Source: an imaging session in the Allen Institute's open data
# A visual cortex that surges when a repeated picture stops

A mouse sat almost motionless for 27 minutes while the same striped pattern flashed in front of it more than 2,200 times. Now and then the pattern failed to arrive and the screen stayed grey for a second. During that empty second, average activity in its visual cortex doubled. Half of the recorded neurons took part, and many kept climbing until the stripes came back and shut them down.

In this resting cortex, the repeated stimulus drove a minority of neurons, held a larger group in check, and left a brief, widespread hush each time it ended. When it stayed away, the larger group overshot its usual level. The circuit was sensitive to timing, but much of that sensitivity can be traced to where it stood in this cycle of suppression and rebound. Whether it also predicted the next stimulus is less certain.

## The circuit and the experiment

The primary visual cortex (V1) receives signals from the eye through the thalamus and passes them to neighbouring areas, including the lateromedial area (LM). In both, excitatory neurons are closely coupled to inhibitory ones, so a stimulus can lower firing as readily as raise it.

This session from the Allen Institute's OpenScope programme followed 1,968 neurons for 73 minutes in one 107-day-old male mouse. They lay at four depths in each area, from about 60 to 385 µm, roughly from the top of layer 2 to upper layer 5. A fast calcium indicator, jGCaMP8s, was targeted to the cell bodies of excitatory and inhibitory neurons alike, so the two cannot be told apart here. Activity is given as the percentage rise in fluorescence over baseline (ΔF/F), with standard errors across trials. Visual responses began 60 to 90 ms after a stimulus appeared.

The mouse had no task and never ran steadily. In the main block, a full-screen drifting grating appeared for 0.37 s, followed by 0.33 s of grey. Occasionally the gap was cut to 0.13 s or stretched to 0.48 or 1 s, or a grating was skipped. The last two cases both leave about a second of grey, and I call them pauses. Blocks before and after kept the same beat, with occasional skips, but mixed 14 directions of motion. A later block showed the single grating with irregular gaps, and only 60% as often. The session also included other grating blocks, a movie and small patches for mapping receptive fields.

## Half the neurons rise during a pause

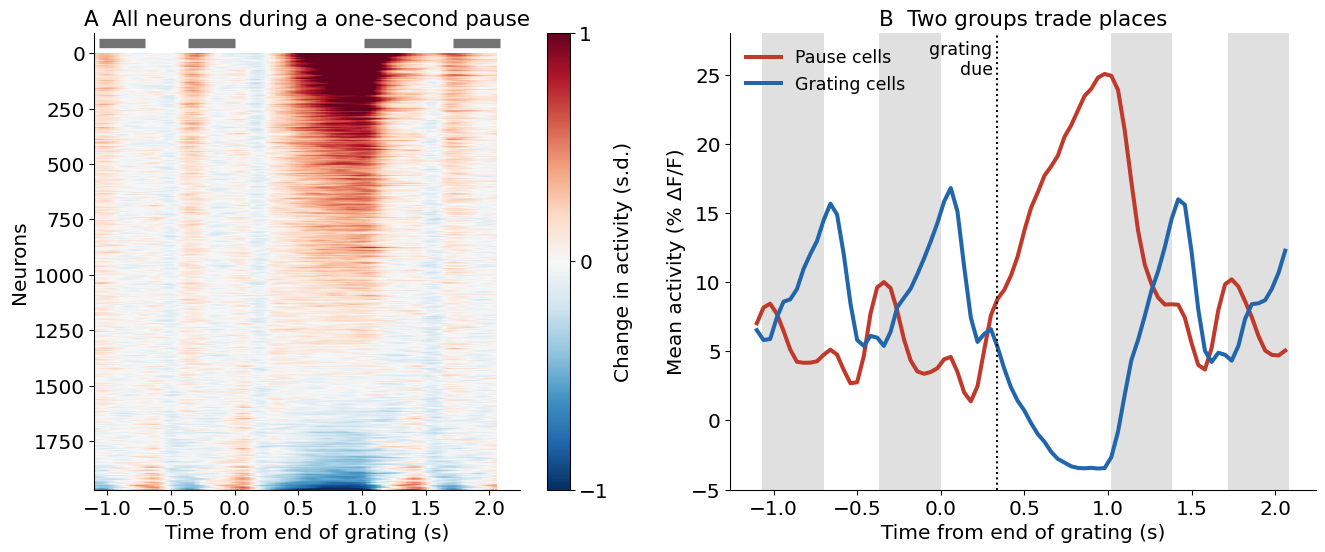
*Grey bars and bands mark gratings. Neurons were sorted and grouped on one half of the pauses and are shown on the other half.*

Mean activity during the ordinary beat was 5.2%. In the second half of the 68 pauses it was 11.2 ± 0.5%. Activity rose reliably in 992 neurons, 50% of the population, which I call pause cells. Stricter measures give 38% after heavier removal of background glow and 34% when only inferred spiking is counted. Pause cells were scattered through every depth in both areas. The rise was somewhat larger in V1, from 5.0 to 12.2%, than in LM, from 5.5 to 10.1%.

The clearest pause cells went from about 4% during the beat to about 21% in the pause. Their activity formed a ramp, with 69% of pause cells peaking in the final 0.2 s, or about half once the lingering of the calcium signal is allowed for. The returning grating cut it by more than half within about 0.2 s. Another 320 neurons (16%) did the opposite. These grating cells built up during each stimulus and sank during the pause.

The cortex therefore did not replay the missing picture. Among tuned neurons, 29% of those preferring the repeated orientation were pause cells, against 59% of those preferring the perpendicular one. That also argues against a simple afterimage of the stripes as the main drive. Beyond the small rebound that follows every grating, only about 1% of neurons gave even a weak, brief peak when the grating was due.

Nor was the mouse startled. Its pupil did not widen during pauses, and the rise was intact when the wheel and the eye were still. It was in fact larger when the pupil was small.

The probable mechanism is a rebound from suppression. A full-screen grating recruits strong inhibition, which would hold down neurons that receive little excitation from that particular pattern. When the grating stays away, they escape, and they seem to do more than return to rest. The session had no long stretch of plain grey, but during the later mapping, when the screen was grey apart from one small patch, pause cells averaged only 6.5%, a third of their level in a pause. Inhibition was not measured here, and a fall and rise in shared excitation could look similar.

## The climb depends on what came before

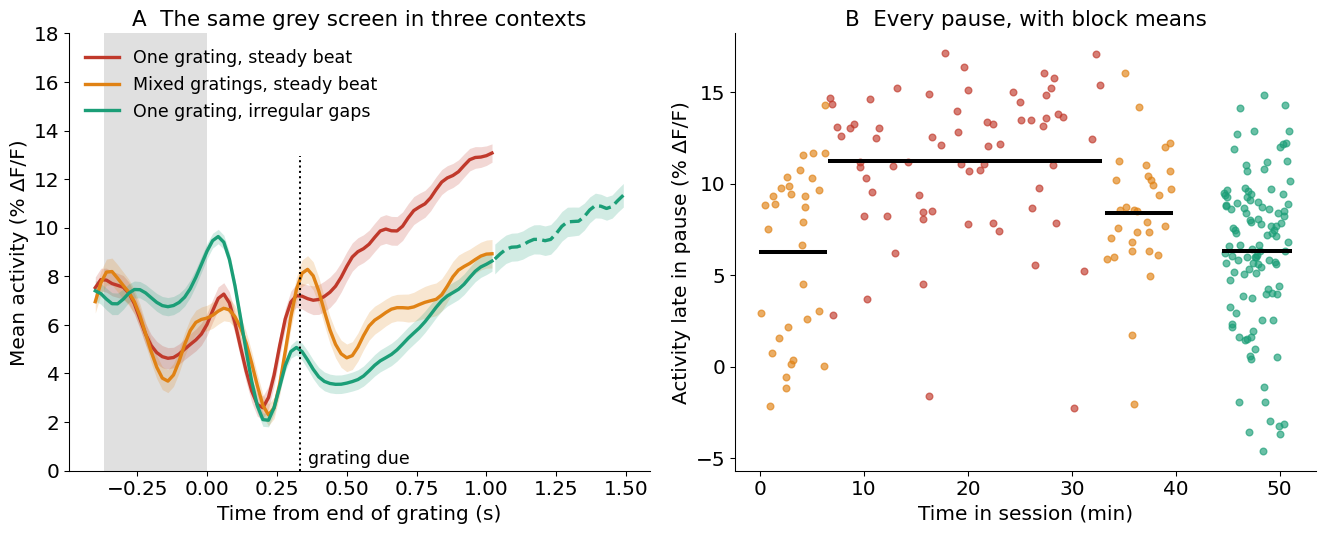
*The dashed green line follows the longest irregular gaps. Coloured shading shows standard errors.*

The same second of grey had different effects in different blocks. Activity reached 11.2% after one grating on a steady beat, 7.3 ± 0.5% after mixed gratings on that beat, and 6.3 ± 0.4% after one grating at irregular gaps. The last value is below the 7.5% during that block's gratings, so a second of grey does not always bring a surge. At matched pupil size the values were 11.2, 7.6 and 6.6%. The mixed blocks came both before and after the main block and both were lower, at 6.3 and 8.4%, so a steady drift through the session cannot explain the difference.

This is the ordering a prediction error would give: the more certain the missing stimulus, the larger the response. The mixed blocks also kept level with the main block until the grating was due and fell behind only afterwards, as that account predicts. Pauses were also rarest in the main block. Other work has found raised V1 activity at omitted elements of a sequence learned over days (Knudstrup and colleagues, 2024, preprint).

Three observations count against a dedicated error signal. First, the irregular block produced much the same ramp, only later. It reached 10.9% after about 1.4 s of grey, and 89% of the neurons it recruited were the same pause cells. Second, the steady and irregular blocks differed before the cortex could know that anything was missing. Around the moment the grating was due, pause cells already stood at 7.8% in the steady block and 4.1% in the irregular one. Third, the response showed little sign of being learned over minutes. It was 10.8% in the first half of the block and 11.7% in the second, and was already large at the first pause, 22 s in, although the beat itself was by then more than six minutes old.

Huang and colleagues (2026) concluded that similar ramps in visual and parietal cortex reflect relaxation from the last stimulus, and found no difference between fixed and jittered timing. This mouse agrees on the form of the ramp but differs on context, which shifted the climb by roughly half a second. My guess is that dense repetition of one pattern weakens the suppression which that pattern recruits, so that neurons escape sooner. The effect would have to build over more than a few stimuli, because two short gaps in a row did not strengthen the climb in the irregular block. Expectation remains a possible cause, since the blocks differ in both predictability and adaptation.

## Each grating leaves a hush behind it

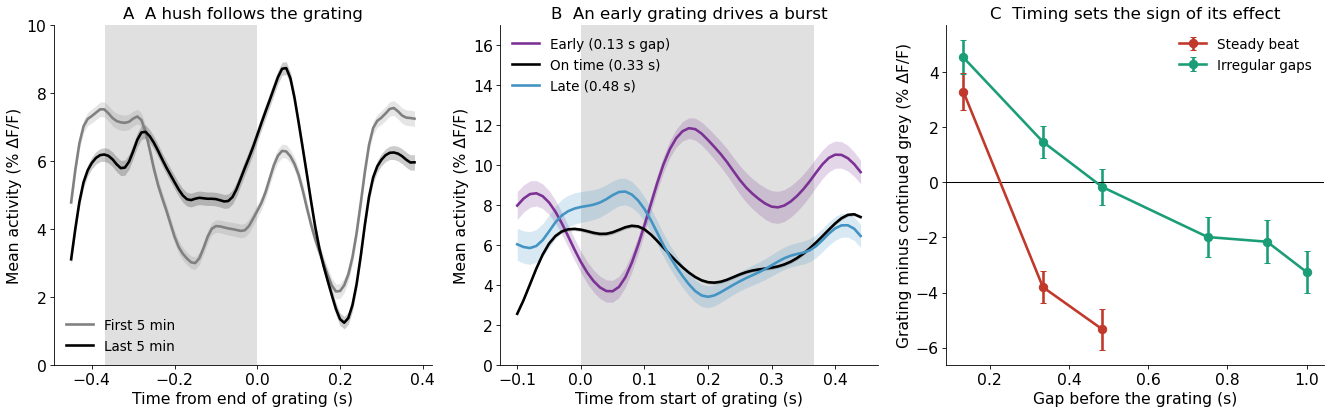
*Grey bands mark the grating. Panels A and B come from the main block. Panel C compares activity during a grating with activity at the same moment when the screen stayed grey.*

The most widely shared response came after the stimulus ended. Mean activity peaked at 8.1% about 60 ms after the grating vanished, fell to 1.2% at about 205 ms, and was back near 7% by 320 ms. The fall occurred on 88% of trials. It involved 89% of neurons, or 59% by inferred spiking, and its timing was nearly the same in V1 and LM. It also kept that timing in the irregular block, and after shorter gratings in another block, so it follows the end of the last stimulus and does not anticipate the next.

The swing from peak to trough grew with time. It went from about 4 percentage points in the first five minutes of the main block to about 7 by minutes 10 to 15, then changed little. A higher peak contributed more than a deeper trough, and the growth remained at matched pupil size. It was not specific to the repeated grating, because the swing after mixed gratings also grew, from about 3 to 6 points.

On single trials, the deepest V1 population often dropped below its usual baseline altogether. Such lulls followed 52% of gratings when the mouse was still and 9% when it moved, although the swing across all neurons shrank only modestly. They were a general feature of quiet rest, and were nearly as common during gratings as after them. Lulls also intruded into the later part of 29% of pauses in the main block, against 63% in the mixed blocks and 56% in the irregular one. This accounts for part of the context effect. Pauses free of lulls still differed, at 12.7, 10.2 and 8.9%.

Peak and rebound are about a quarter of a second apart, which matches one cycle of a known rhythm. Visual stimuli can evoke 3–5 Hz oscillations in awake mouse V1 (Einstein and colleagues, 2017), and these have been tied to the loop between thalamus and cortex (Nestvogel and McCormick, 2022). The hush may be the silent phase of such a cycle. A clear second dip followed during pauses in the mixed blocks, but not in the main block. Imaging at 9.5 frames per second, with no thalamic recording, cannot settle this.

## An early grating meets the rebound

Simple fatigue predicts that a stimulus arriving too soon should give a weaker response. Here the opposite happened (panel B above). Gratings after a 0.13 s gap were accompanied by 9.5 ± 0.6% activity, against 5.3% for those on time. Activity was higher in 364 neurons and lower in 33. Gratings that came 0.15 s late gave an ordinary 5.2%, although they were just as rare and nearly as far off the beat.

Surprise is not needed for the burst. The same short gap gave a similar 8.5 ± 0.6% in the irregular block, where it was one of several common gaps. Its advantage over the 0.33 s gap was smaller there, however.

Compared with leaving the screen grey, the grating changed the sign of its effect (panel C). In the main block it added about 3 points when early, subtracted 3.8 when on time, and subtracted 5.3 when slightly late. In the irregular block the crossover came later, at a gap of about half a second. Much of this slope arises because activity on grey keeps rising, giving the grating more to suppress.

The likely explanation for the burst is a coincidence in time. Input from an early grating reaches the cortex during the hush, and its response unfolds just as the network rebounds. Both groups of neurons contributed. Grating cells were driven harder, reaching 20% against 11% on time and 4% had the screen stayed grey. Pause cells were suppressed less, standing at 7% against 4% on time and 9% on grey. In the main block, total inferred spiking was about that of the rebound on grey alone, but different neurons supplied it.

## Preferences survive 2,200 repeats

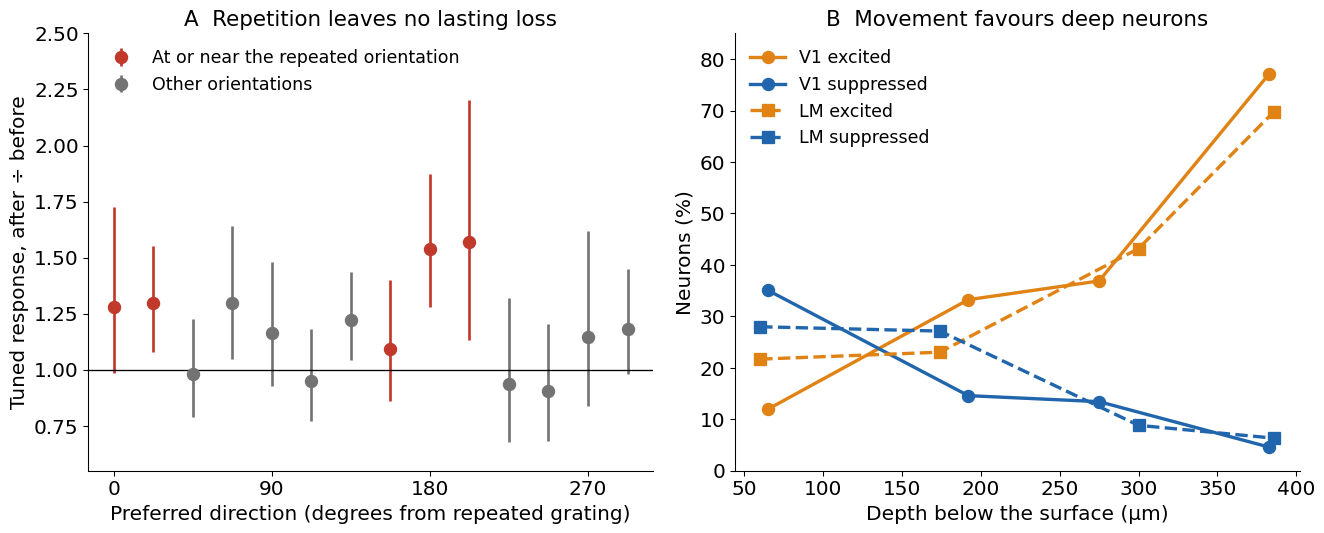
*Panel A compares the mixed blocks before and after the repetition, with 95% intervals. Panel B shows the share of neurons that changed when the mouse began to move.*

While population activity swung widely, individual neurons kept their preferences. In the first mixed block, 63% were tuned for direction or orientation. Of these, 84% preferred the same orientation to within 22.5° when the same sequence was shown half an hour later, where chance would give 40%. Tuning curves correlated at 0.73 between halves of the first block and at 0.69 between equal samples from the two blocks. A readout of the population patterns in the first block identified which of 14 directions was shown on 96% of the later trials.

Repetition did weaken responses while it lasted. The roughly 130 neurons preferring the repeated direction gave 20% when it was one of many, and 11% in the first five minutes of repetition. But they did not go on declining. They gave 14% in the last five minutes and 24% once the mixture returned.

Unexpectedly, the tuned response of neurons preferring orientations within 22.5° of the repeated one ended up 33% stronger than before (95% interval 19 to 48%). Other neurons gained 8% (0 to 17%). This is tentative. I chose the grouping after seeing the data, the largest gains were for motion roughly opposite to the repeated direction, and the gain at that exact direction was uncertain.

A fast, reversible adaptation probably sits on top of stable wiring, perhaps with a slow strengthening beneath it. The well-known potentiation of V1 responses to a familiar grating emerges only after hours that include sleep (reviewed by Montgomery and colleagues, 2022), so the gain seen here should not be equated with it.

## Fidgeting wakes the deep layers

The mouse moved the wheel during only 4.5% of the session, in 72 brief bouts that widened the pupil's diameter by about 31% on average. The neurons' reaction depended steeply on depth (panel B above). Near 385 µm, 77% of V1 neurons and 70% of LM neurons were excited, and only 5 to 6% were suppressed. Near 60 µm, just 12% and 22% were excited, while 35% and 28% were suppressed.

The gradient was alike in both areas and survived heavier removal of background glow, which left 50 to 60% of deep neurons excited, though small shifts of the tissue during movement cannot be fully excluded. A neuron's response to movement said almost nothing about its response to a pause (correlation 0.10), which is further evidence that the pause ramp is not a small arousal.

Movement ended the lulls in which deep neurons spend part of quiet rest, but that was only a small part of their gain. The deepest V1 population rose from 4 to 12%, and still from 6.5 to 13% with lulls left out, so signals of arousal or movement probably also excite it. The suppression near the surface could come from inhibitory cells in layer 1 recruited by arousal, but that is a guess.

## Large events are rare and scattered

Broad participation did not mean that many neurons burst at once. The median neuron produced 7 large calcium events per minute, with the middle 80% of neurons ranging from 1.5 to 17. A typical event reached 75% ΔF/F and lost more than half its height within 0.2 s. The busiest tenth of the neurons supplied a quarter of all events.

A standard grating was accompanied by such an event in 6% of neurons, no more than in an average half second, and only three neurons responded that way on more than half of the repeats. An equal stretch of a pause held one in 10%. Even a pause cell had a large event in that stretch in only 16% of pauses, against 4% of gratings. Single spikes probably often escaped detection, so these figures describe strong firing.

The ramp is thus a rise in the odds of firing, spread across many neurons, with a different subset bursting each time. A shared rebound from suppression would produce this, as would a weak shared excitation. Pause cells were also ordinary visual neurons: 57% were tuned for direction or orientation, and 96% responded reproducibly to two showings of the movie.

## What this mouse suggests

In this one resting animal, each grating set off a sequence: selective drive with broad suppression, a hush 0.2 s after the end, a rebound, and then a slow climb. The next stimulus landed somewhere on that sequence, and its effect depended on where. In the main block, a downstream area watching total activity alone could have caught about 70% of pauses and 40% of early gratings, with false alarms on 5% of ordinary beats. What remains unexplained is why a steady beat of one pattern brings the climb forward. Separating expectation from adaptation would take regular and irregular blocks with the same stimulus density, interleaved, and with inhibitory neurons identified.

